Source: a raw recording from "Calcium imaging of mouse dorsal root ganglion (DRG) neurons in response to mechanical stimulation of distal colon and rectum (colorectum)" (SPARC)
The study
Colorectum, spinal nerves and DRGs from T12 to S1 are removed together and kept in Krebs solution at 32–34°C. The gut is stimulated mechanically or chemically while a whole ganglion is imaged, to characterise colorectal afferents and locate them among the ganglia.

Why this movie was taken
It is one of many recordings across ganglia and mice, not chosen for what it shows. It is a T13 ganglion, zymosan group (sex and age not given). VGLUT2 sensory neurons express GCaMP6f (brighter when calcium rises). Only a small share of a ganglion's neurons serve the colon. The file name suggests graded distension (15 to 60 mmHg), but this is not certain; onset times are not recorded. Left: widefield fluorescence, reduced in size. Right: the same field aligned, showing local rise over baseline relative to surroundings (black none, white 6%), lightly smoothed; it hides field-wide changes, and focus shifts, movement or debris can light it up. Rings or crescents there are probably dust. 158 frames, one in 5 of 788, so brief events can be missed; no time stamps (complete recordings last about 30–35 s). Scale unknown.

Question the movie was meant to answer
Do any neurons in this ganglion change their calcium signal during the recording, and if so which and when?

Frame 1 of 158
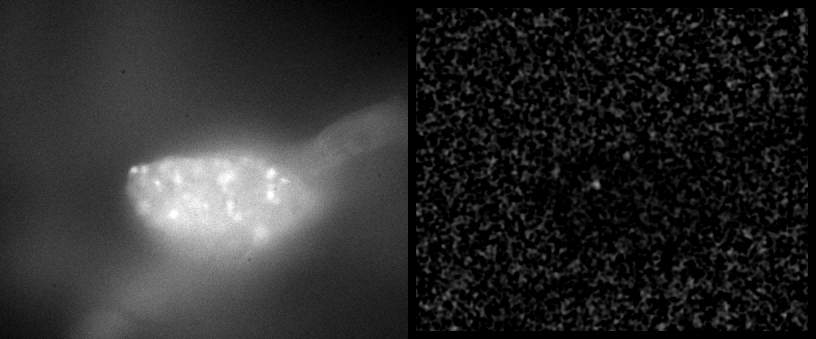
This T13 ganglion houses the cell bodies of sensory neurons whose axons split, one branch running to peripheral tissue and the other to the spinal cord. A nerve trunk leaves one end, and a fainter, out-of-focus band near the other is probably its continuation. When an ending in the colorectum is stretched, mechanically gated channels depolarise it and spikes travel past the ganglion; as they invade the soma, voltage-gated calcium channels open and GCaMP6f brightens. A soma's rise therefore reports firing indirectly, and decays more slowly than the spikes. Distension, if that is the stimulus, should recruit only the few neurons serving the gut. Zymosan is used to inflame the colon and can sensitise such afferents, but one recording cannot show that.

For now the ganglion looks mostly quiet. A couple of dozen somata stand out against diffuse glow from deeper cells, but their steady brightness may reflect indicator level, focus or resting calcium, so it does not mark them as active. In the change map one soma-sized spot, in the half of the ganglion away from the nerve trunk, sits modestly above baseline, with two weaker spots nearby. These may be neurons with slightly raised calcium, perhaps spontaneously active, but a single frame cannot exclude noise or a small focus shift.

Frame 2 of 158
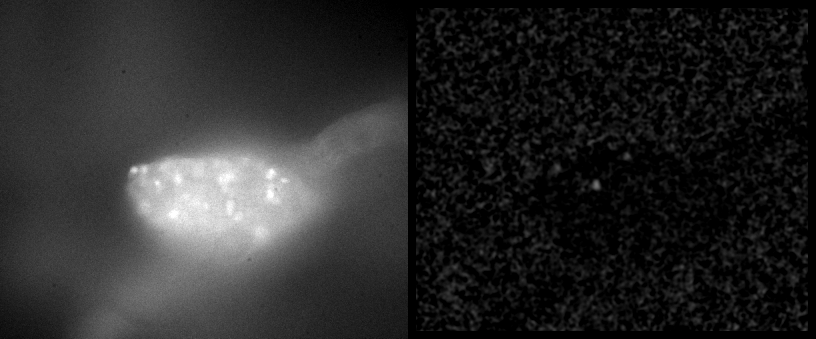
The ganglion stays mostly quiet and no further neuron has clearly joined in, so there is no sign yet of a stimulus-driven volley. The soma-sized spot away from the nerve trunk is still raised at about the same strength and in the same place, and the two weaker spots remain too. This makes random noise, which I allowed for at the first frame, a less likely explanation, at least for the strongest spot.

If a complete recording lasts 30–35 s, only about 0.2 s has passed. GCaMP6f signals in cell bodies typically outlast that, so this neuron could be firing at a low rate or still clearing calcium from spikes before the recording began. A small focus offset relative to the baseline would look equally steady. A gradual decline confined to this soma would favour calcium clearance, while repeated rises would favour ongoing firing.

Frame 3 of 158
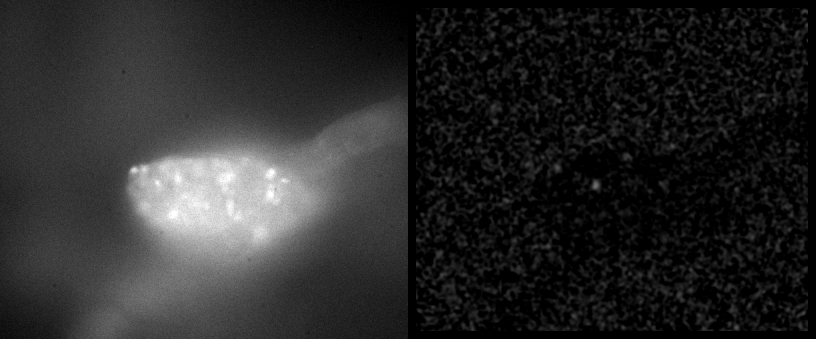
The ganglion did not visibly change over this interval: no new soma has risen, so there is still no sign of an afferent volley from the gut. The strongest spot keeps its place and roughly its strength for a third sampled frame, and the two weaker ones are still detectable. The one nearer the nerve trunk looks slightly fainter, but by no more than the frame-to-frame flicker, so it cannot be read as calcium recovery.

Persistence in one place makes random noise still less likely for the strongest spot, but does not show that this neuron is firing. Probably only about 0.4 s has passed since the first frame, too short to separate slow calcium clearance from low-rate firing that holds calcium up. A fixed focus offset from the baseline also remains possible, and could lift all three spots together without any spikes.

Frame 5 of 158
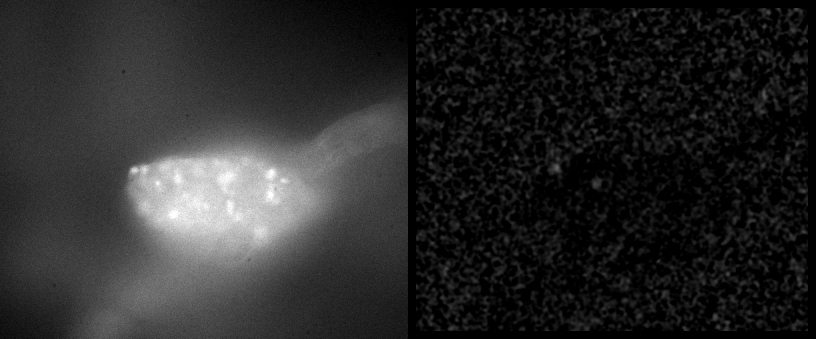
The ganglion still shows no afferent volley, but its faintly raised spots no longer behave alike. The soma that has been strongest so far has lost about 40% of its signal since frame 3, probably in 0.4 s. The spot nearer the nerve trunk has sunk into the background, while the one near the ganglion's far tip has grown slightly and is now the stronger of the two that remain.

A falling signal confined to one soma inside the ganglion is what calcium clearance would look like: with few new spikes, pumps and exchangers remove calcium and GCaMP6f dims. The drop is larger than the flicker, so that reading gains support, though two samples are few. A fixed focus offset lifting all three together now fits less well. The tip spot lies at the ganglion's edge beside bright somata, with a darkened crescent next to it, which is the pattern slight tissue movement leaves, so it is not evidence of firing.

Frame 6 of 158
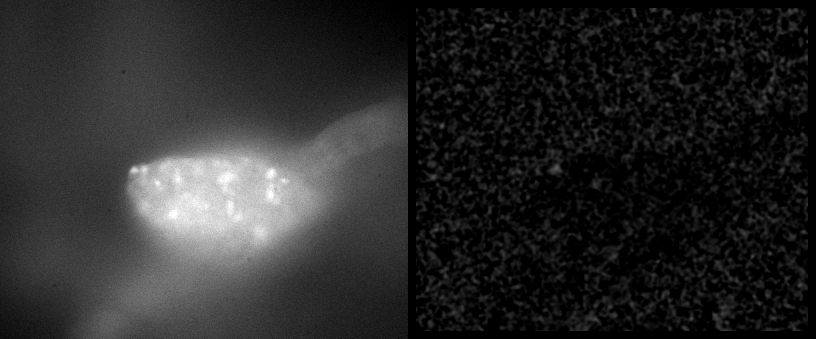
The soma that was strongest at the start has dimmed again, to about half its frame 3 level, and now only just clears the flicker, while the spot near the ganglion's far tip stays near its earlier level. No other soma has risen, so there is still no sign of a volley from the gut.

A further drop in the same cell strengthens the idea of calcium clearance after earlier spikes, with pumps and exchangers lowering calcium and GCaMP6f then dimming. Sustained firing at a rate that holds calcium up now fits less well. Halving in probably 0.6 s is plausible for this indicator, but the rise was not recorded, so earlier spiking is only inferred.

The bright somata are as sharp as before and the ganglion has shifted very little, so blur or movement is unlikely to have weakened this signal. The tip spot's persistence at a bright edge remains ambiguous.

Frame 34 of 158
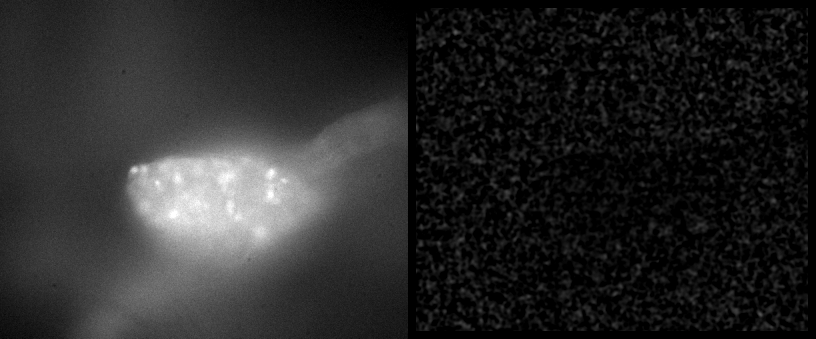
The ganglion is at rest at frame 34, but one soma-sized place was probably active in between. It lies about three soma widths from the soma that was strongest at the start, so it is a second cell, and it rose by only about 1% at frames 11–16, 23–28 and 30–32, for roughly half a second to a second each. Repeated rises in one place suit brief bursts of a few spikes, though each is close to the flicker.

The first soma kept falling, was down to about a fifth of its starting level by frames 8–9 and did not rebound. Its smooth decay, with a time constant near 1.2 s, fits calcium clearance after spikes fired before the recording. Early bleaching fits poorly, since the bright somata show no such fade relative to their surroundings, and settling would not pick out one interior soma; a local focus change is not excluded. The tip spot faded by about frame 16, and its marginal position beside a dark crescent points to movement.

The bright somata stayed steady throughout, so their brightness says nothing about changing firing. If distension has begun, it has recruited few cells here.

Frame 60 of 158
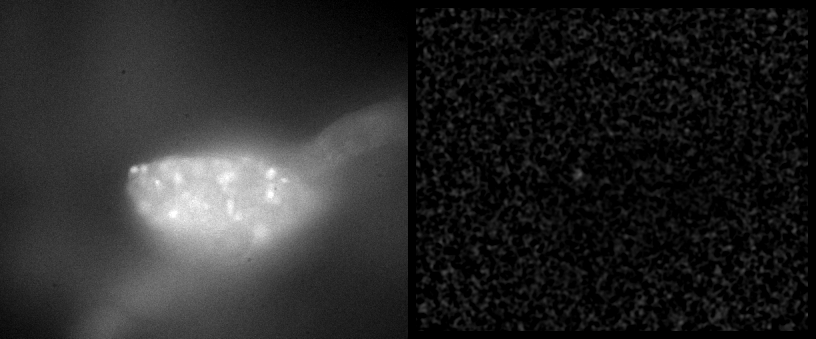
One neuron has probably begun to respond more firmly, at the place that flickered three times in the first 32 frames. It was flat up to frame 55. Its signal appears at frames 56–57 and climbs to frame 60, over probably 0.8 s, while staying confined to one soma. That suits GCaMP6f when several spikes open calcium channels in the soma in quick succession, and is hard to explain as flicker.

The rise is only a percent or two, so the cell may have fired few spikes or lie deep under scattered light. Neighbouring bright somata do not change with it, which argues against tissue movement, though a small local focus shift remains possible. It lies about three soma widths from the soma that was strongest at the start, so it is a different cell. With onset times missing, this could be distension-driven or spontaneous; a decay at indicator speed would support calcium.

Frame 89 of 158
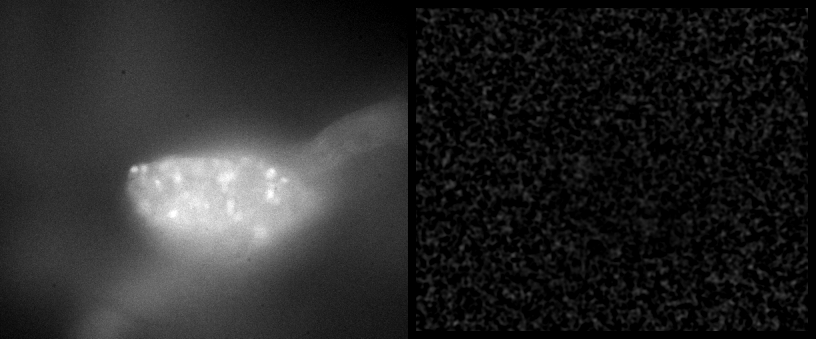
The ganglion is close to rest again: the neuron that responded around frame 60 held its calcium up until about frame 67, then lost most of it by frame 69 or 70. The raised phase lasted probably 2 s, and the fall took roughly half a second, a pace at which pumps and exchangers could clear calcium once a short run of spikes stops. That graded fall in one fixed place makes calcium more likely than a passing focus shift.

The cell did not go fully silent. The same place rose by about 1% at frames 71–74, was flat at 77–82, and rose again weakly from frame 83, so the smudge at frame 89 is probably one more small rise. These are near the flicker, but they recur at one soma, which suggests occasional low-rate firing.

No other neuron has joined in; a small spot at the ganglion's margin at frame 88 fades at once. No slowly adapting afferent is visibly sustaining a response here, though weak or deep firing could be missed.

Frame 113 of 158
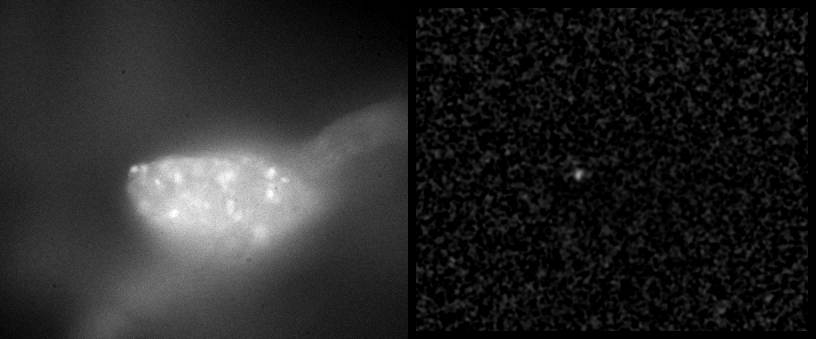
The neuron that responded around frame 60 is now holding its calcium up more strongly, the clearest response so far. Its soma-sized spot lies at the same place to within a small fraction of a cell width, so this is almost certainly the same cell. After weak rises up to frame 94, the signal climbs from about frame 95 to a peak near frames 104–107, probably over 2 s, then stays at roughly 3–4% over baseline to frame 113.

The gradual climb suggests spikes adding calcium faster than pumps and exchangers remove it, and the plateau suggests that entry and removal then balance; a single brief burst would more likely have jumped and begun to decay. With this indicator in other DRG neurons, spikes stay separate up to 4 Hz and merge into a raised level at 8 Hz (PMC6513768); sampling here is too sparse to count them. The bright somata stay flat, which argues against tissue movement, though a local focus shift is not excluded. A diffuse patch at the ganglion's margin in frames 110–111 is probably movement.

A colorectal afferent driven by stronger distension would fit, but so would spontaneous firing.

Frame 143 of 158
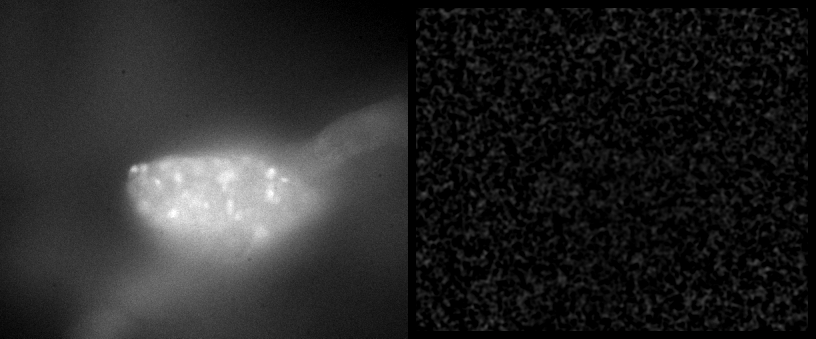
The neuron that was holding its calcium up has returned to baseline, probably because its firing slowed or stopped and pumps and exchangers cleared the calcium. The way down was uneven. From frame 113 the signal fell to roughly half by about frame 121, then recovered partly twice, near frame 124 and at frames 130–136. Slow clearance alone would fall steadily, so the cell probably fired again at lower rates.

From frame 138 it faded in one smooth run and was lost in the flicker by about 142, probably within 1 s. That is a plausible pace for GCaMP6f once spikes stop, and a graded fall in one fixed place makes calcium more likely than a focus shift. A faint patch at the ganglion's margin at frames 139–140 suggests slight tissue movement, but the ganglion's small shifts do not follow this cell's signal.

The end of a distension, adaptation or a spontaneous pause would all look alike. No other neuron has joined in.

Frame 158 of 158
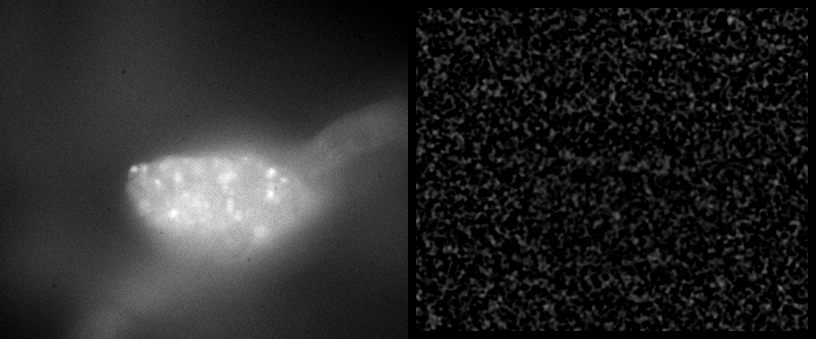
The ganglion ends the recording at rest, with no neuron holding calcium above its surroundings in frames 153 to 158. The responding neuron showed only a faint rise of about 1% near frames 147–149, close to the flicker, so its firing has probably stayed low. At frame 158 the flicker grows even where there is no tissue, so it is not ganglion activity, and the faint, diffuse streak along the ganglion's margin is not soma-shaped.

Across the movie, the best-supported answer is one neuron in the half away from the nerve trunk. It was raised weakly at about frames 56–67 and strongly from about 96 to 140, with smaller rises before and between. A second soma, the strongest at the start, faded over the first 8 or 9 frames in the way calcium clears, though its rise was not recorded. The two weaker early spots lie at the margin and are probably movement. Such sparse activity fits the few colonic neurons expected in a ganglion, but without onset times neither distension nor a zymosan effect can be assigned. Brief, deep or ganglion-wide activity could have been missed.

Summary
DRG neurons carry spikes from peripheral endings toward the spinal cord. When spikes invade a soma, calcium enters and GCaMP6f brightens, then dims as the cell clears calcium. Most of this ganglion stayed flat, including the steadily bright somata. Three faint spots were present at the start. One, a soma inside the ganglion, faded smoothly with a time constant near 1.2 s, as calcium would after spikes fired before the recording. The other two lie at the margin and are probably movement.

Another soma-sized spot, about three cell widths from that one and in the half away from the nerve trunk, rose repeatedly. Its rises centre on the same point to within a small fraction of a cell width, so they are almost certainly one neuron. Weak rises of about 1% came at frames 11–16, 23–28 and 30–32. A firmer one ran over frames 56–67 (about 10–15 s if the recording lasts 30–35 s), with small ones near 71–74 and 83–94. The strongest built up from about frame 95, peaked around 104–115 (20–25 s), and stayed partly raised, unevenly, until about 140 (26–31 s). No other neuron clearly joined in, and the ganglion ended at rest.

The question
Largely answered as to which and when, not why. One neuron very probably changed its calcium: moderately at about frames 56–67, and clearly from about 96 to 140. Frame 113 shows its compact spot, and frames 34 and 158 show the same place near baseline. Bright neighbouring somata changed by well under 1%, and the ganglion's sub-pixel shifts do not follow the signal, so movement is unlikely; a local focus change is not fully excluded. A second neuron was probably recovering from earlier firing in frames 1–8, but its rise was not recorded. Without onset times, the movie cannot show whether distension drove the responses, nor whether either cell serves the colon. Deep, brief or ganglion-wide activity could have been missed.

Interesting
1. The last long episode was stronger and longer than the one before, in the same cell. This could be graded coding of stretch, sensitisation, or bursts of spontaneous firing. I am confident in the difference, not the cause. In a published protocol for lumbosacral ganglia, distension rises through 15, 30, 45 and 60 mmHg in 5 s steps (PMC6513768), but the timing here is unknown. In another recording of this ganglion, listed as Lyr2, a different neuron had its strongest rise starting at nearly the same point (about frame 97 of 158). That would fit a shared timed stimulus, but one match may be chance. Test: align to a pressure trace, repeat steps in varied order, and compare with uninflamed mice.

2. The strong rise built up over about 2 s, held, sank to roughly half, recovered partly twice, then ended within about 1 s. That could be firing that speeds up, adapts, resumes in bursts and stops. My confidence is moderate, because the later dips are small and spikes cannot be counted at this sampling. Test: record every frame with a calcium-insensitive reference dye, and record spikes from the cell.

3. Before the firm rises, the same soma rose weakly three times. These are more likely low-rate firing than noise, since they sit at the place that responded later, but each is close to background. Test: make long unstimulated recordings, then block conduction from the gut or sodium channels.

